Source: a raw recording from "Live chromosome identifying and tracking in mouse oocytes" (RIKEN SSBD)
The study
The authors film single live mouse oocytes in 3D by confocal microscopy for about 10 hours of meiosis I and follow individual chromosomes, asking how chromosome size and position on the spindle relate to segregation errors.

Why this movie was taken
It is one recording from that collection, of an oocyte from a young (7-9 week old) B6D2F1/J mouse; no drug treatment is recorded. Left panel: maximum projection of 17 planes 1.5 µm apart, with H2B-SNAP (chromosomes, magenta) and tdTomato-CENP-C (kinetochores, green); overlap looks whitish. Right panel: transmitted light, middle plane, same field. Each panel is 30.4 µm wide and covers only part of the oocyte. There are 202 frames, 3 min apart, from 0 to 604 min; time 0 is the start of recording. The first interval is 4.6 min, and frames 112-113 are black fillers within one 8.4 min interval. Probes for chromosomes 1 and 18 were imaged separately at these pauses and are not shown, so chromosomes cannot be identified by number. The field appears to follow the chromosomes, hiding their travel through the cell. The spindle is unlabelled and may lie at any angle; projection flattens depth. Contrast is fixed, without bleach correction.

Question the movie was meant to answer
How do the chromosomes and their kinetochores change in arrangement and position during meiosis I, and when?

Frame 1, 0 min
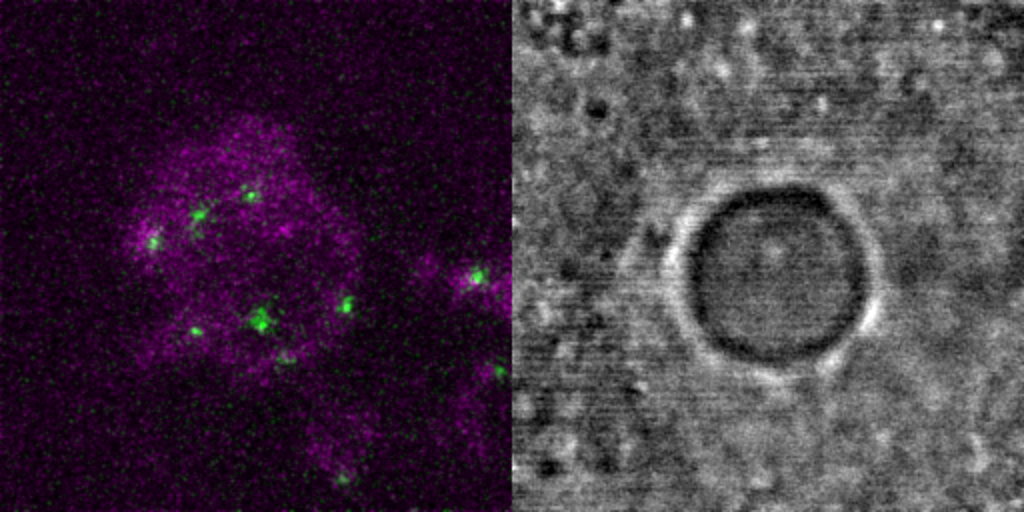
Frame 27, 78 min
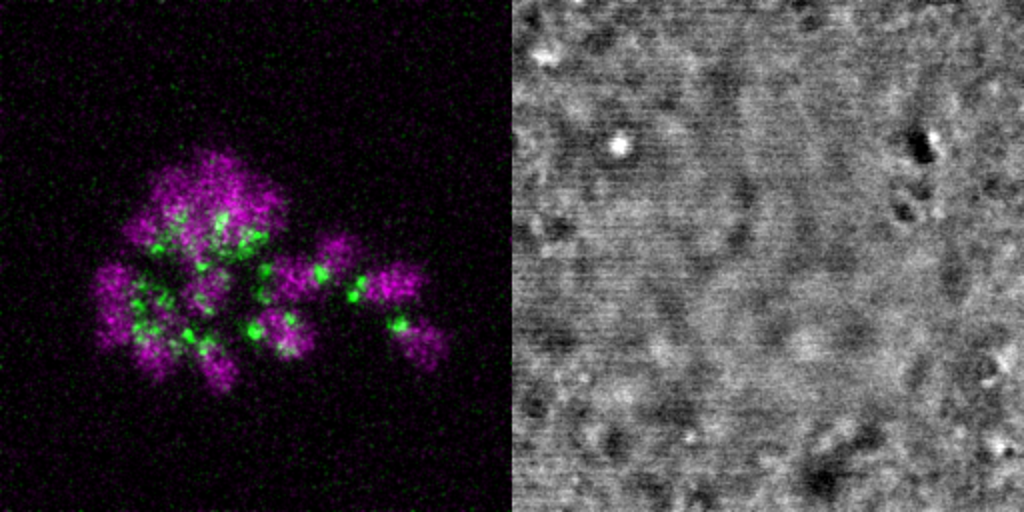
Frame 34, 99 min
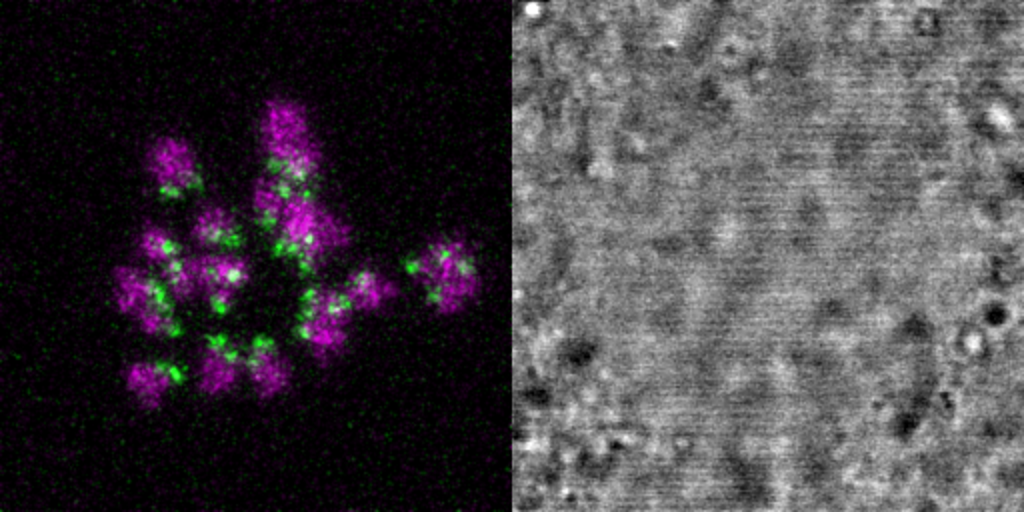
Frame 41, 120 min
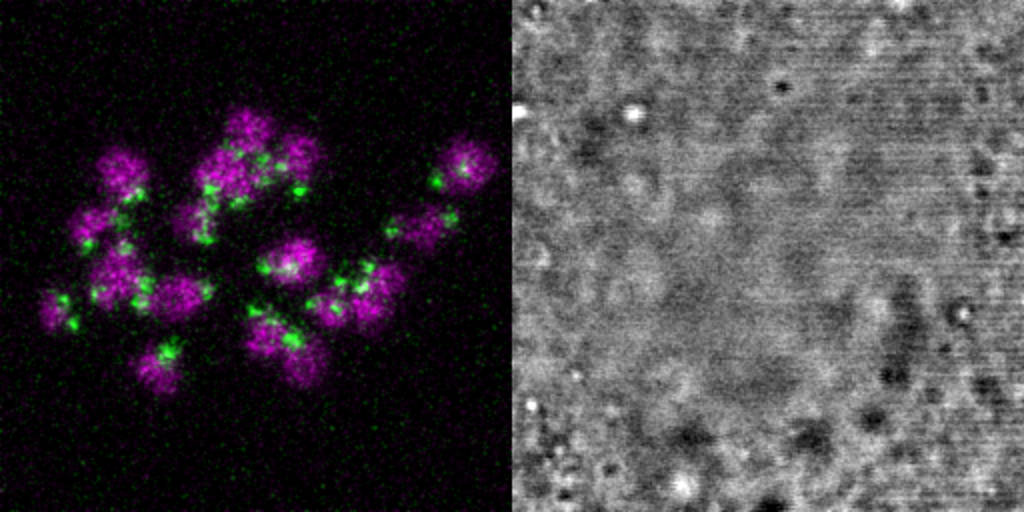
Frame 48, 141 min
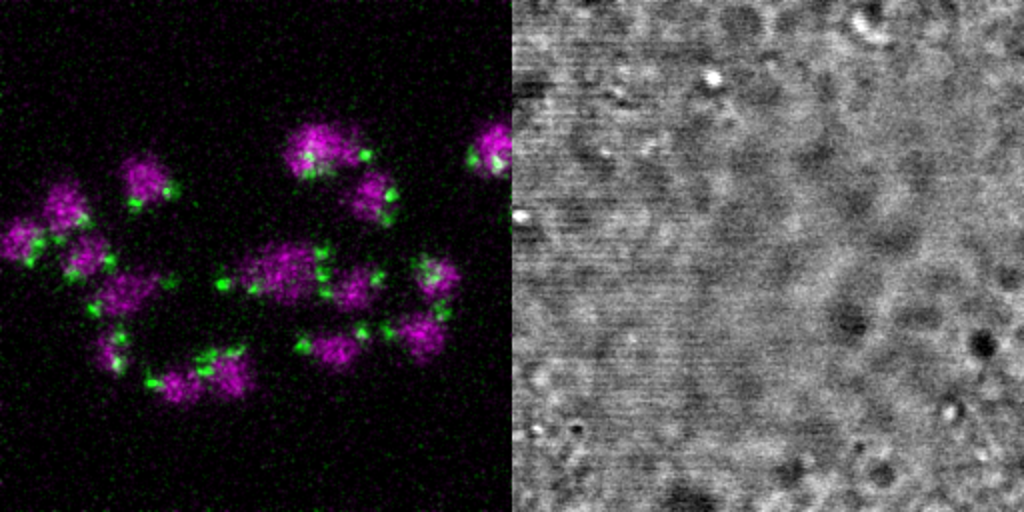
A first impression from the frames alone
Late-gathering outliers may descend from chromosomes that were not attached to the nucleolus. Seen: at 0-15 min a few CENP-C-bearing chromatin patches lie several micrometres from the perinucleolar shell. At 33-51 min about four bodies still lie apart on that side while the rest collapse into the former nucleolar space. Two remain outlying to 120-135 min, and a small set of outliers is again present on that side from 159-183 min. Inference: a chromosome's place in the germinal vesicle could persist as late capture, poor orientation and late congression. The link across 138-159 min is broken because the outliers leave the field, so identity is a guess. If real, a pre-meiotic position would help predict which chromosomes are slow.

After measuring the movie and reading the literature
Longest late stray was not an early stray
In one mouse egg cell, the few chromosomes that started away from the nucleolus gathered late, but the chromosome that strayed longest afterwards was not either of the last two early strays and probably came from the main group.

The general question cannot be tested here: that needs 3D tracks of all 20 chromosome pairs in many oocytes, and this is one oocyte in projection with no second movie.

Before nuclear breakdown most centromere clusters sit on the nucleolus: seven lie within 2.5 um of its edge and three lie 6-10 um beyond in frames 1-3. As the nucleolus dissolves, the attached chromosomes collapse into its place and about five bodies stay out on one side. Three of the five merge by about 40, 62 and 72 min; two (A, B) stay out until they leave the field at 135-138 min. That part of the observation is right. Having farther to go is a sufficient explanation, though the cause is untested. Relative to the spreading group, A and B become somewhat less extreme with time.

The proposed continuation is not supported: 0 of 3 later outlying bodies examined is A or B. The edge body at 141 min is a pair from inside the group, seen together with A and B just before. The most persistent later outlier, O, separates at 156 min from overlapping pairs already in view at 135 min, again together with A and B. No body crosses the nearby field edges before O separates, and the summed chromosome signal of that cluster shows no added body. The third, on the left, comes from the left side of the group, by a weaker track. A fourth body, re-entering at about 165 min, could be A, B or the pair that left at 141 min, and stays unresolved. That O began on the nucleolus is inference: one early joiner is lost in the mass, and two others are followed only by eye.

Kinetochores give a mixed answer. One of A and B has its two CENP-C clusters 3.4-4.2 um apart in 6 of 6 frames (117-132 min) while still far out, as a pair pulled both ways would look. The other has them 1.7-2.0 um apart, which would fit slow orientation. O's are 0-1.8 um apart in 9 of 9 frames, 156-237 min. Orientation itself is unseen without a spindle label.

Projection can only shorten distances, so the separations are real, but it can fake contact and 'same side', and the moving 30 um field creates the break in the record. Chance also matters: with no effect of starting place, two late outliers would both miss five of 20 about 55% of the time.

Nearest known result: in human somatic cells, peripheral chromosomes congress later (PMC9300461). What is left as new is an untested question. The dataset's own paper could not be checked. Verdict: early strays real and ordinary; their link to the clearest late stray fails.

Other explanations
R1, the reader's proposal: the persistent later outliers are the early strays. For: similar image side; A and B unseen from frame 47; D' untraceable. Against: O's ancestors coexist with A and B, no edge crossing, conserved H2B. Likelihood 0.07 for A or B as O; about 0.2 if D', C or D are included.

R2: A or B is the body re-entering at frames 55-57 and is also slow. For: the bright double body at frames 60-71 resolves into two, and the unstretched one of A/B was still close-paired at frame 45. Against: E left by the same edge at frame 49 and is bright, so E explains one of the two. Another body entering at frames 52-56 joins the right group with kinetochores at opposite ends. Likelihood 0.3, not resolved.

R3: projection or excerpting artefact. Projection only shortens distances, so separations of 10-19 um are real, but 'joined', 'near' and 'same side' can be produced by projection; field shifts and the 30 um crop create the apparent disappearance at 138-159 min. Likelihood 0.03 for the separations, 0.5 for 'same side'.

R4: chromosome size or type sets lateness. Not testable: probe identities are not shown.

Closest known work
Nearest: PMC9300461 (opened in passages): in human somatic mitosis, peripheral nuclear chromosomes take longer to congress and mis-segregate more. Same idea (place at nuclear breakdown predicts congression); differs in cell type, and its reference is the nuclear centre and spindle poles, not the nucleolus. Left as new: only the untested question of nucleolus contact in mouse oocytes.

PMC10014578 (opened in passages): human and pig oocytes cluster chromosomes with actin, from nucleolus-associated or scattered starts; it says mouse oocytes do not form such a cluster.

PMC4016838 (opened in passages): time-lapse of mouse oocyte chromatin with and without a perinucleolar ring; condensation where the nucleolus was at breakdown; no single-chromosome following in the passages read.

PMC11503394 (opened in passages): review of the karyosphere, its breakdown and the prometaphase belt; no such prediction in the passages read.

PMC4507009 (opened in passages): 3D kinetochore tracking in mouse MI from prometaphase, about age errors; no hit for 'nucleolus' or 'initial position'.

PMC12457643 (opened in passages): position on the spindle equator, not in the germinal vesicle.

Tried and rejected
Automatic blob linking (residual median 0.75 um, 95th percentile 2.3 um): stopped on O going back at frame 68 and forward after frame 57, and merged A with B. Not used as proof for O or for A/B; its L track is only suggestive.
Transmitted-light registration: correlation about 0.14-0.44, with implausible jumps at frames 6-19. Not used.
Centre-to-nearest-rest distance: floored at 2.5 um by the exclusion disc, and at early frames contaminated by the bodies' own chromatin. Only centroid distances and rms ratios are quoted; the rms ratio went against A and B staying equally extreme.
Automatic maximum kinetochore separation sometimes includes a neighbour's cluster; the 3.4-4.2 um values use the body's own two ends.
H2B sums use hand-placed discs and vary by about 16%; an added body would be roughly one third.
First draft stated the E, O and 'five bodies' claims without counts and omitted the unstretched member of A/B; corrected.

